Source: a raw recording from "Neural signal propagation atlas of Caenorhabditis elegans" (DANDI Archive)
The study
The authors stimulate single head neurons of immobilized, awake C. elegans, usually one about every 30 s, with a cell-sized two-photon spot while imaging calcium across the head. They ask how activity propagates between neurons and how this compares with the anatomical wiring.

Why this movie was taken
It is a short excerpt of one of many recordings (113 wild-type-background animals, up to 40 min each) collected to build the atlas; it was not chosen for what it shows. Worm 34 is an L4 larva, strain AML462, with nuclear GCaMP6s (brighter = more calcium) and the light-activated actuator GUR-3/PRDX-2 in its neurons. Left: fluorescence. Right: dF/F against the first 7 s, orange up, blue down, saturating at ±82%, each frame averaged with the one before. Small spots are neuronal nuclei; much larger blobs are probably not neurons. Each frame is a maximum projection of about 25 planes, so depth is lost; 2 volumes/s, 0 to 58.99 s, scale not recorded. A ring marks the laser's aim from 3 s before a pulse and is red during it: IL2DR at 7.7–8.2 s (54% from left, 78% from top of each panel) and an unidentified neuron at 38.5–39.0 s (52%, 58%). Motion and bleaching are uncorrected; movement gives paired orange and blue edges, and a flash only during a pulse can be artefact. The view may be rotated or mirrored.

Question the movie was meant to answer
Does calcium change in the targeted neuron or in other neurons after each pulse, and if so where, when and in which direction?

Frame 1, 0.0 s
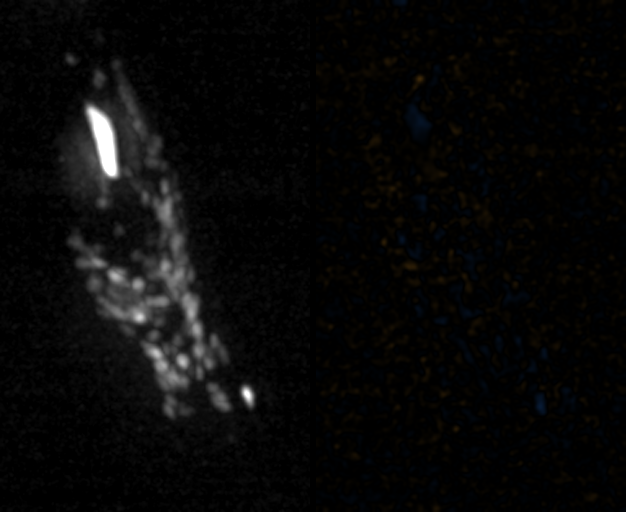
The system is the head nervous system of an L4 worm, whose neuronal nuclei cluster in ganglia around the pharynx. GCaMP6s sits in the nuclei and reports calcium that rises there after a neuron depolarizes. Most *C. elegans* neurons signal with graded potentials through chemical synapses and gap junctions, and also release neuropeptides extrasynaptically, so one driven cell can excite or inhibit others within seconds, or leave them unchanged. GUR-3/PRDX-2 makes the targeted neuron light-sensitive. The first target will be IL2DR, a ciliated inner labial sensory neuron known to be cholinergic [PMC4769160]. Its position at one end of the cluster suggests that the nose lies that way, since IL2 cell bodies lie anterior to the nerve ring.

At this moment no neuron is being stimulated, and the network is near its own baseline: dF/F is mostly weak, scattered noise without a coordinated rise or fall. The isolated bright nucleus beyond the cluster is at its baseline; the clearest dip, about 20% in this one volume, lies over the pair of nuclei beside it and could be lower calcium or a small displacement. Baseline brightness differs among nuclei, but expression and depth contribute, so it does not rank their activity. Nor does flat dF/F mean silence, because steady calcium would be subtracted. The large, saturated body near the opposite end is probably not a neuron.

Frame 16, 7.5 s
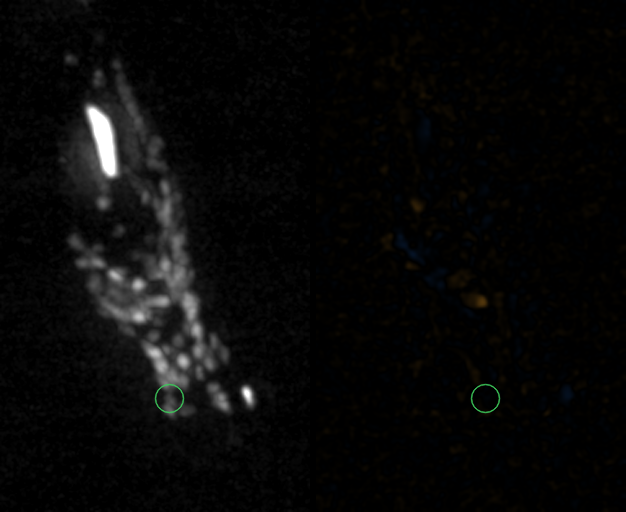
The network is changing on its own before IL2DR has been driven. The laser is only aimed at this point, and IL2DR stays close to its baseline. Meanwhile one elongated nucleus in the middle of the cluster, near the gap between its two arms, gains nuclear calcium: a faint spot at 6.0 s is clearly stronger and fills the nucleus by 7.5 s, roughly 30–40% above its first 5 s. This neuron lies exactly where the second pulse is due to be aimed, so the coming target is spontaneously active. The nuclei around it hardly move, so depolarization explains the rise better than displacement. In awake worms, spontaneous activity is ordinary, so ongoing network drive is a likely cause, but these frames cannot identify the input.

Other neurons are losing calcium at the same time. The isolated bright nucleus has slipped about 10% by 6.0–7.5 s, and nuclei in the shorter arm dim slightly. If these neurons keep rising or falling after the pulse, IL2DR cannot be credited with starting them.

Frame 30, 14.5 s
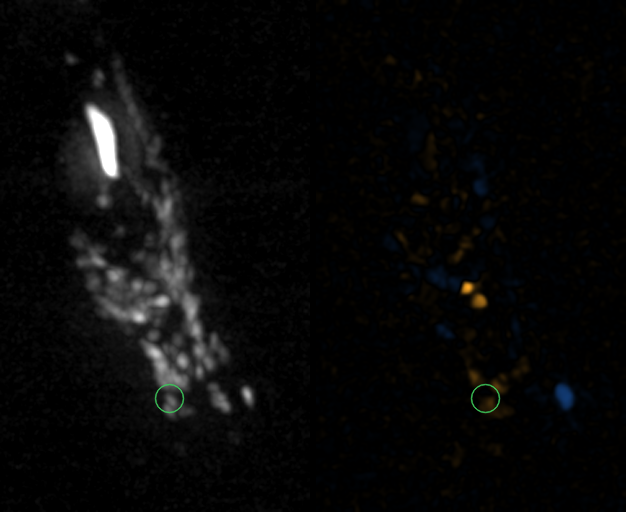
IL2DR now begins to gain calcium, about 4 s after its pulse and alongside other neurons. During the pulse its spot brightens by half for a single volume and is back at baseline by about 8.5–9 s, so that flash is probably artefact. From about 11.5–12.0 s a nucleus within the aim rises again, to some 40% above baseline by 14.5 s, while the nuclei touching it change less. The delay is long for direct drive but possible for nuclear GCaMP6s, whose signal lags the membrane.

The mid-cluster neuron that was already active flickers, ebbing to near baseline at 12.0 s and returning more strongly. An adjacent, separate nucleus starts rising at about 11 s, has nearly doubled by 12.0 s and is brighter still at 14.5 s. Shared input or coupling could link that pair, and because it rises together with IL2DR, a common spontaneous event is a fair alternative to a light response.

The isolated bright nucleus has lost about 40% of its signal without moving, as has, more weakly, a nucleus in the longer arm. Inhibition or fading tonic drive is plausible, but both declines began before the pulse, so it did not start them.

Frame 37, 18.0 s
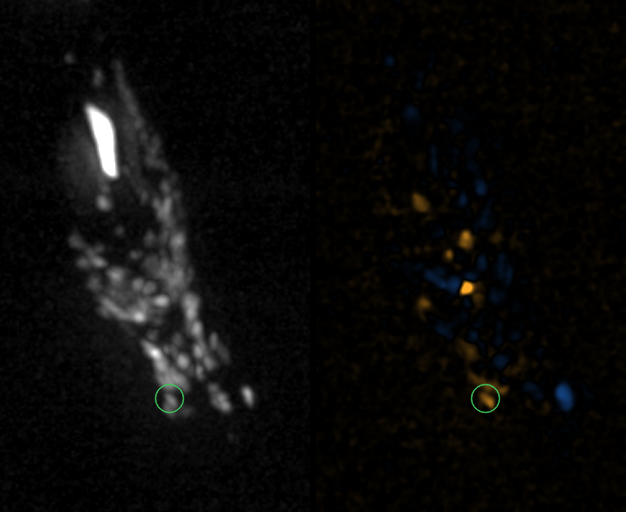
The network keeps reconfiguring long after the 0.5 s pulse, and the strongest mid-cluster activity now belongs to the later-recruited neuron. That partner has tripled in brightness by 17–18 s, whereas the neuron that was active before the pulse, the coming second target, stays moderately raised and flickers from volume to volume. Half-second flicker of this kind is too fast for nuclear GCaMP6s and probably reflects how each depth sweep samples the nucleus. A neighbouring nucleus on the partner's other side dims by about a third over the same seconds, which could be reciprocal inhibition.

IL2DR's delayed gain strengthens to about 90% above baseline by 17–18 s, roughly 9 s after its light. The nuclei around it gain much less and hardly move, so a slow response in the target is now the better reading, although spontaneous activation is not excluded. A nucleus at the near edge of the aimed spot has also begun to rise, after IL2DR.

Two nuclei toward the large saturated body gain calcium gradually from about 14 s. They may be joining ongoing activity or receiving slow signals; timing cannot tell these apart. The isolated bright nucleus stays low, at about half its starting signal.

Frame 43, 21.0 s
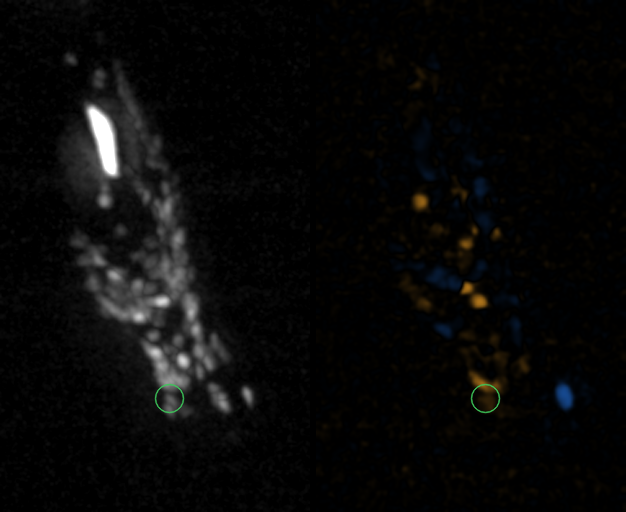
Activity in the mid-cluster pair is shifting back toward the neuron that fired first. The later-recruited partner passes its maximum at about 17–19 s and falls from roughly triple to double its baseline by 21.0 s, while the original neuron, only moderately raised at 18.0 s, is a compact nucleus about 60% above baseline at 19–21 s. This could reflect fading drive to one cell and steady drive to the other. Reciprocal inhibition is possible, but both neurons are raised together, which argues for overlapping drive. The two nuclei keep their places, so a tissue shift exchanging their signals is unlikely.

Of the two nuclei recruited toward the large saturated body, the one nearer the pair weakens, whereas the one beside the body holds its calcium, so they no longer behave as one group. The isolated bright nucleus stays low.

IL2DR's gain recedes from about 90% to about 50% above baseline, as expected of a response that has peaked some 10 s after the light. The nucleus at the edge of its spot keeps rising instead, so the two follow separate time courses; whether IL2DR helped to recruit it cannot be told from one trial.

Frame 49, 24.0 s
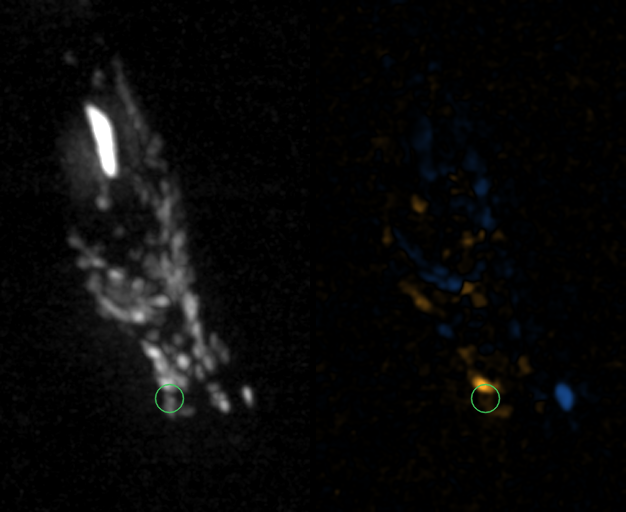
Activity is building in a nucleus at the edge of IL2DR's targeted spot while the mid-cluster pair quiets. This nucleus has climbed steadily since about 15 s, from some 40% above baseline at 21.0 s to 70% at 24.0 s, and now resolves into a compact source with no matching loss beside it, so calcium is rising in one neuron. Other labial sensory neurons have cell bodies in this region, but this one cannot be named. IL2DR, within the spot, stays about 40% above baseline, though part of that may be light spreading from its brighter neighbour. The neighbour's rise began after IL2DR's, so slow synaptic or peptide signalling from IL2DR is possible, but about 16 s after the pulse spontaneous activity is as plausible.

The later-recruited mid-cluster neuron falls to about 70% above baseline, and the original one drifts down more slowly; the nucleus beside the large saturated body also weakens, suggesting fading drive. The isolated bright nucleus stays low. The pair's brief dips and recoveries are volume-to-volume flicker in nuclei that keep their positions, so the slow fading is the biological change.

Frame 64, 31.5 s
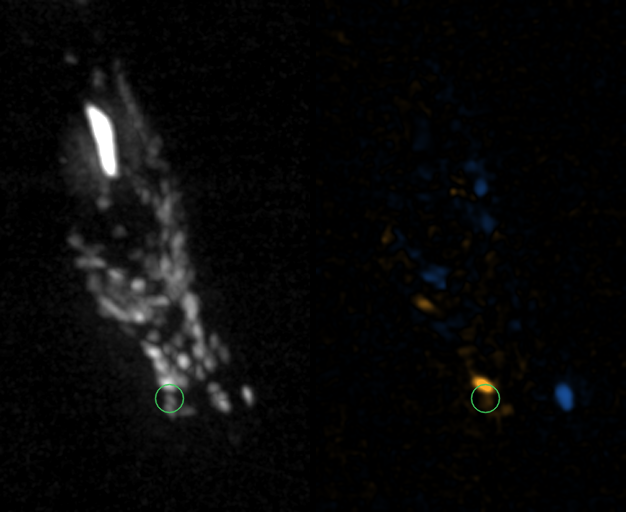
The head network settles into a steadier state, in which a few neurons hold their calcium while much of the earlier activity subsides. The neuron at the edge of IL2DR's targeted spot keeps strengthening, from about 70% above baseline at 24.0 s to about double by 29 s, and holds that level through 31.5 s. GCaMP6s signals usually decay within seconds, so this plateau implies continued calcium entry, probably from sustained depolarization. The isolated bright nucleus stays at less than half its starting signal over the same period; overall brightness is unchanged, so bleaching does not explain it.

The first-active mid-cluster neuron returns to baseline by about 29 s and its partner nearly so, while the nucleus that had dimmed beside the partner recovers, as if their shared drive had lapsed. A nucleus in the shorter arm, raised since about 17 s, stays some 40% above baseline while another, well separated in the same arm, stays about a third below; they are too far apart for displacement to explain, so both are probably real.

IL2DR remains about 50% above baseline, partly perhaps light from its bright neighbour. Since IL2DR rose first, it could have contributed to the neighbour's plateau, but nothing here shows that it did.

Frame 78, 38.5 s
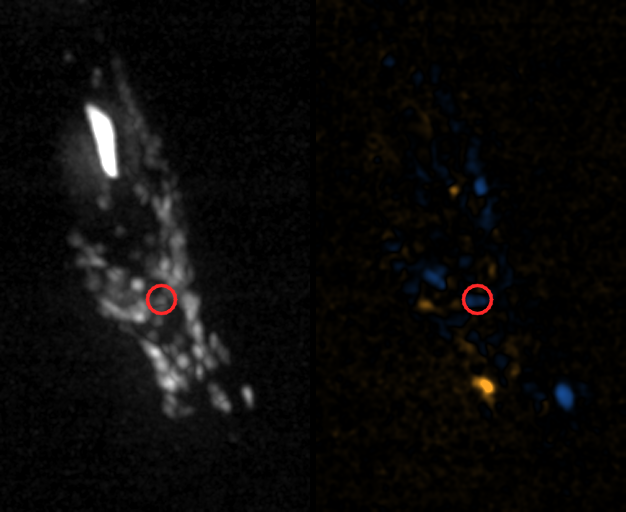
The second pulse has just begun, and its target shows no rise yet. This target is the mid-cluster neuron that was active before and after the first pulse; its earlier bout is over, and its calcium has sunk about 20% below baseline by 35–38 s, so it enters the pulse from a quiet state. Light acting on GUR-3/PRDX-2 should depolarize the neuron, but nuclear GCaMP6s needs time to follow, so this is mainly the pre-response state. The faint brightening across empty background at 38.5 s is probably laser artefact, not network-wide excitation.

Before the pulse, the neuron at the edge of IL2DR's former target spot reaches its highest calcium so far, a little more than double its baseline at 36–38 s, and the isolated bright nucleus stays low. These opposite states now span well over ten seconds, consistent with maintained drive; both nuclei keep their positions. A small nucleus toward the large saturated body climbs from about 35% to 90% above baseline between 34 and 39 s, so this pulse cannot have started its rise. In the shorter arm, one nucleus stays raised and another low, each changing too slowly and too far from the other for displacement.

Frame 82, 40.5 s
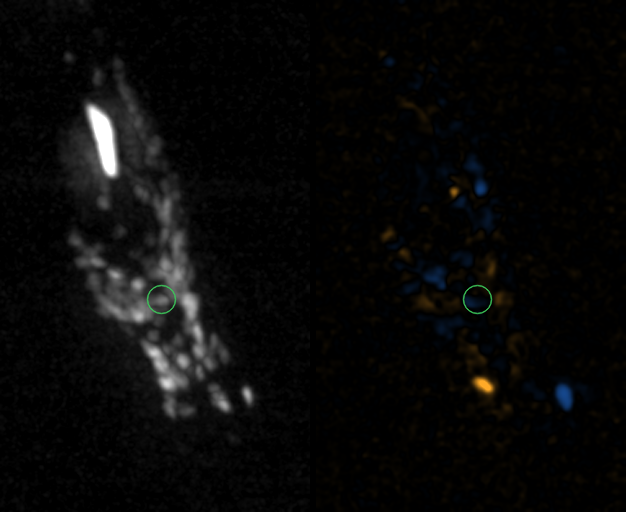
The targeted neuron does not visibly respond within about 2 s of pulse onset. Apart from a one-volume flash at 39.0 s, during the light, its nuclear calcium signal stays below baseline through 40.5 s, much as it was before, so this is neither clear activation nor light-driven inhibition. GUR-3/PRDX-2 may have driven it too weakly, the nuclear signal may lag, or the aim may have missed the cell. The faint glow over empty background has gone by 40.0 s, after the pulse, supporting a laser artefact; frame averaging explains why a trace remained at 39.5 s.

No other neuron shows a clear, isolated response. Weak gains appear at the far end of the shorter arm and, by about 10–15%, in a longer-arm nucleus beside the target. The longer-arm nucleus does not shift measurably, so its change may be real, but it is small and cannot be credited to a target that has not yet risen. The neuron near IL2DR's former target spot stays high and the isolated bright nucleus stays low, so the pulse has not visibly disturbed either maintained state.

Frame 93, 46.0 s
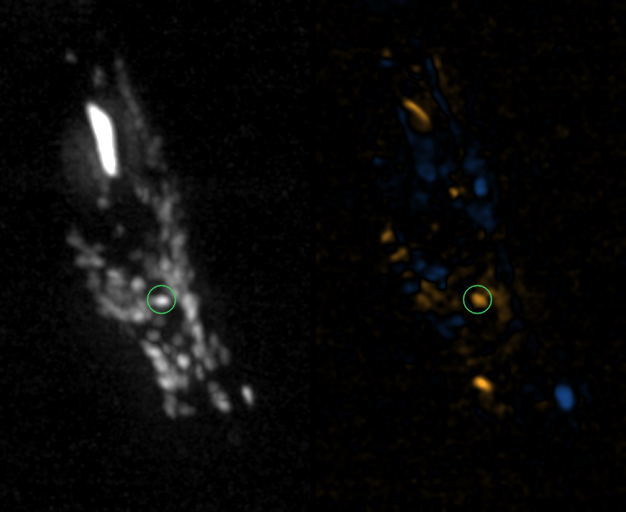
The targeted neuron now responds, late and slowly: its nuclear calcium climbs for several seconds after the light has ended. It leaves its dip at about 41 s, is some 40% above baseline at 42 s and 55–60% at 43–44 s, and by 46.0 s is about 90% above it, roughly double its level just before the pulse. There is no matching loss beside it and the nucleus stays in place, so displacement explains this poorly. GUR-3/PRDX-2 probably kept the cell depolarized beyond the pulse, while calcium entry and nuclear GCaMP6s lagged behind. The same neuron also rose without being targeted early in the movie, so spontaneous activation cannot be excluded from one trial. This weakens my earlier suggestions that the drive was too weak or the aim had missed.

A possible follower is only beginning: tissue touching the target is about 20% above baseline at 43–45 s and 40% at 46.0 s, behind the target itself. The large saturated body has started to shift, but the neurons near the target have not moved with it. The neuron near IL2DR's former spot stays high, though slightly past its maximum, and the isolated nucleus low, so this activation has not visibly overturned either state.

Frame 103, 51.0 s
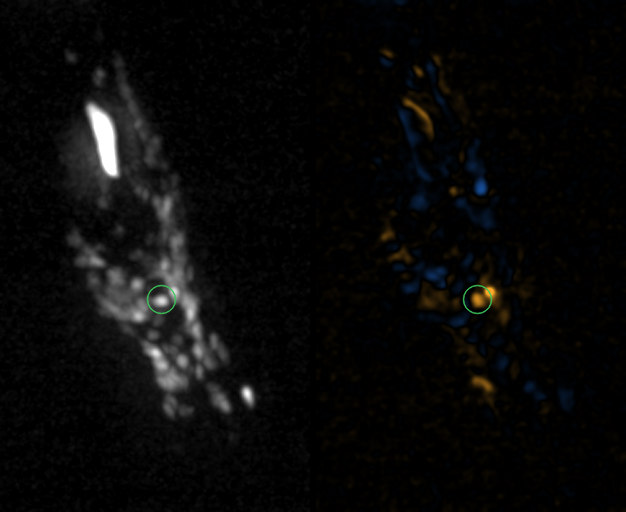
The targeted neuron's calcium has stopped climbing and holds at roughly 80–90% above baseline from about 46 to 51 s; the brighter volume near 49.5 s and the slip at 51.0 s lie within its volume-to-volume flicker. A plateau this long after half a second of light suggests depolarization outlasting the pulse, perhaps through persistent GUR-3/PRDX-2 signalling or recurrent input, smoothed by nuclear GCaMP6s.

A candidate follower is now clear: a small source touching the target climbs from about 40% above baseline at 46 s to 100% by 51.0 s, reaching half its rise about 4 s after the target did. It stayed flat during the target's earlier bout, when the target was 60% raised, so spillover from the target is unlikely. Coupling or synaptic drive could recruit it, but so could shared spontaneous input.

The two maintained states are ending. The isolated bright nucleus begins to regain calcium at about 48–49 s and is nearly at baseline by 51.0 s, a quick return without displacement that fits release from inhibition or returning drive. The neuron near IL2DR's former spot fades slowly, to about 65–70% above baseline. The target's role in either change is unproven.

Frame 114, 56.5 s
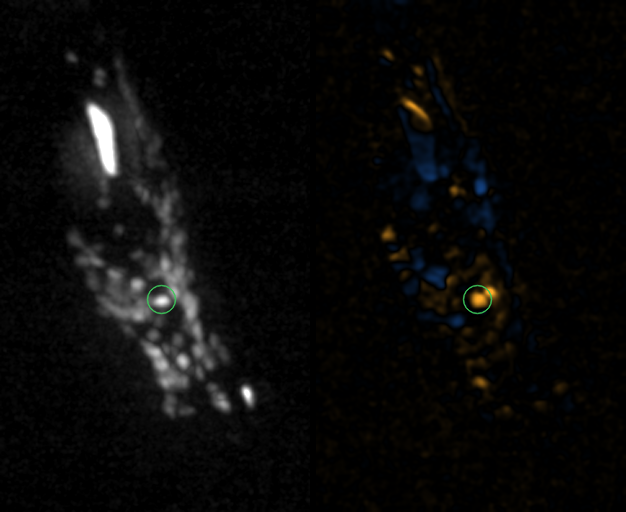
The targeted neuron keeps its calcium high 18 s after its pulse, without a real further climb. Its signal stays about 75–105% above baseline through 56.5 s, the same range it reached by 46–50 s, so the brightest moments are flicker on a plateau. Because the light lasted only 0.5 s, calcium entry must be outlasting it, probably through lingering GUR-3/PRDX-2 signalling, the neuron's own excitability or recurrent input. Long-lasting rises are not peculiar to this cell: in other animals of this dataset, some targeted neurons also stay raised for ten seconds or more after a pulse.

The adjacent candidate follower also holds, at about twice its baseline, and its small fluctuations go up and down with the target's rather than against them. Two raised, stationary nuclei fit recruitment or shared input better than signal redistributed between them, although recruitment by the target remains unproven.

The isolated bright nucleus is back at baseline, and the neuron near IL2DR's former spot declines further, to about 40–50% above baseline. Several nuclei in the longer arm stay low, one of them having dimmed gradually since before the first pulse; that is too local for general bleaching, so falling drive or inhibition is possible, though depth drift could contribute.

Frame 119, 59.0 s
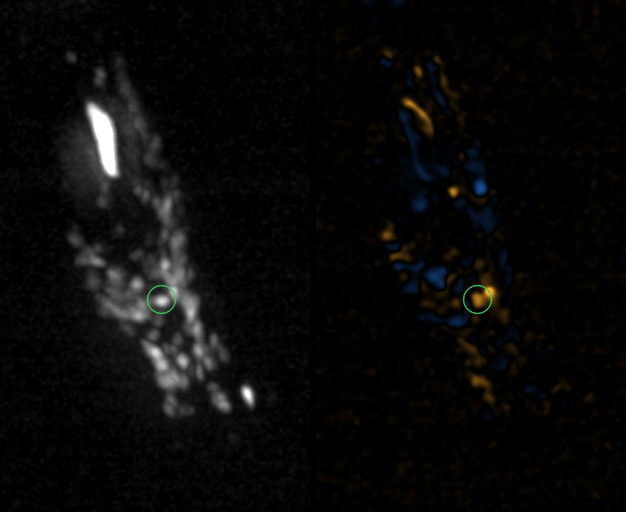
The targeted neuron is still active as the recording ends, 20 s after its pulse. Its signal dips for about two volumes at 58.0–58.5 s and is back near 90% above baseline at 59.0 s. A drop and recovery that quick is too fast for nuclear GCaMP6s and lies within the flicker seen throughout the plateau, so there is no sign yet that calcium entry has waned.

The touching candidate follower remains about 70–100% above baseline. It flickers with the target rather than against it, which fits two active neurons and not a signal passing back and forth during small shifts. Coupling, synaptic drive or common input could all hold them up together.

The small nucleus toward the large saturated body stays at about twice its baseline, while its longer-arm neighbour stays low; neither can be tied to the pulse, since both changes began earlier. The rise near IL2DR's former spot persists at about 40%, and the isolated bright nucleus is at baseline. Overall, the second target shows a strong delayed rise and IL2DR a weaker one with a similar delay; one neuron follows the second target by a few seconds, but propagation remains unproven from these single trials.

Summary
In the worm's head ganglia, neurons signal through graded potentials, synapses, gap junctions and peptides, and nuclear GCaMP6s reports their calcium with a lag. The network was active before any stimulation: a mid-cluster neuron, the later second target, was rising by 6.0–7.5 s and stayed raised until about 28 s, while an adjacent partner rose from 11 s, tripled by 17–19 s and faded. After IL2DR's pulse (7.7–8.2 s), a nucleus within the aim began rising at about 11.5–12 s, was about 90% up at 15–18 s and then receded. The isolated bright nucleus fell from about 6 s, stayed below half its starting signal from about 20 to 48 s and recovered by 51 s. A neuron at the edge of IL2DR's spot rose from about 15 s, peaked at 36–38 s and faded slowly. After the second pulse (38.5–39.0 s), its target rose from about 41 s, had doubled from its pre-pulse level by 46 s and held a plateau to the end. A touching neuron followed about 4 s later and also held. The neurons hardly moved; mainly the large saturated body shifted.

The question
Partly answered. Both targets gained calcium after their pulses, each with a delay. The second target's rise is absent at 40.5 s, clear at 42–43 s and sustained at about 80–100% above baseline from 46 to 59 s. IL2DR showed a one-volume flash during its light, probably artefact, then a smaller rise from about 4 s after the pulse. Rises of more than 40% over comparable seconds were rare away from pulses, in this movie and four others (about 1% of neurons and windows), which favours a light response. Yet the second target had risen on its own earlier, and other neurons rose together with IL2DR, so light is the probable but unproven cause. The neuron touching the second target, rising from about 43–46 s, is the best candidate follower: it was flat during the target's earlier bout, so it is not spillover. Other rises and falls began before a pulse or came many seconds later. Propagation is not demonstrated by single trials.

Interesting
First, the second target was already active early in the movie, about 60% up at its best. After the pulse it rose further, to 80–100%, and recruited or was joined by a different neighbour: its early partner stayed silent and the touching neuron, silent before, switched on. The light may have driven the cell into another network context, or two spontaneous bouts may differ. Confidence is high in the identity, low in the cause; repeated and sham pulses with identified cells would test it.

Second, its plateau outlasted half a second of light by 20 s. GUR-3 with PRDX-2 senses light and hydrogen peroxide in the I2 neurons [PMC9521893], so a lingering chemical signal is possible, as are intrinsic plateaus or recurrent feedback. Targets in some other animals of this dataset also stayed raised for ten seconds or more. Confidence is high for the rise, low for its cause; actuator-free worms and *unc-13* or *unc-31* mutants would separate these.

Third, the isolated bright nucleus was low for about 30 s while the neuron beside IL2DR was high. The first fell before the second rose and recovered within about 3 s while the second faded over 20 s, so a simple reciprocal link is unlikely; they may follow different network states. I am confident in both changes, not in a link. Silencing one neuron would test it.

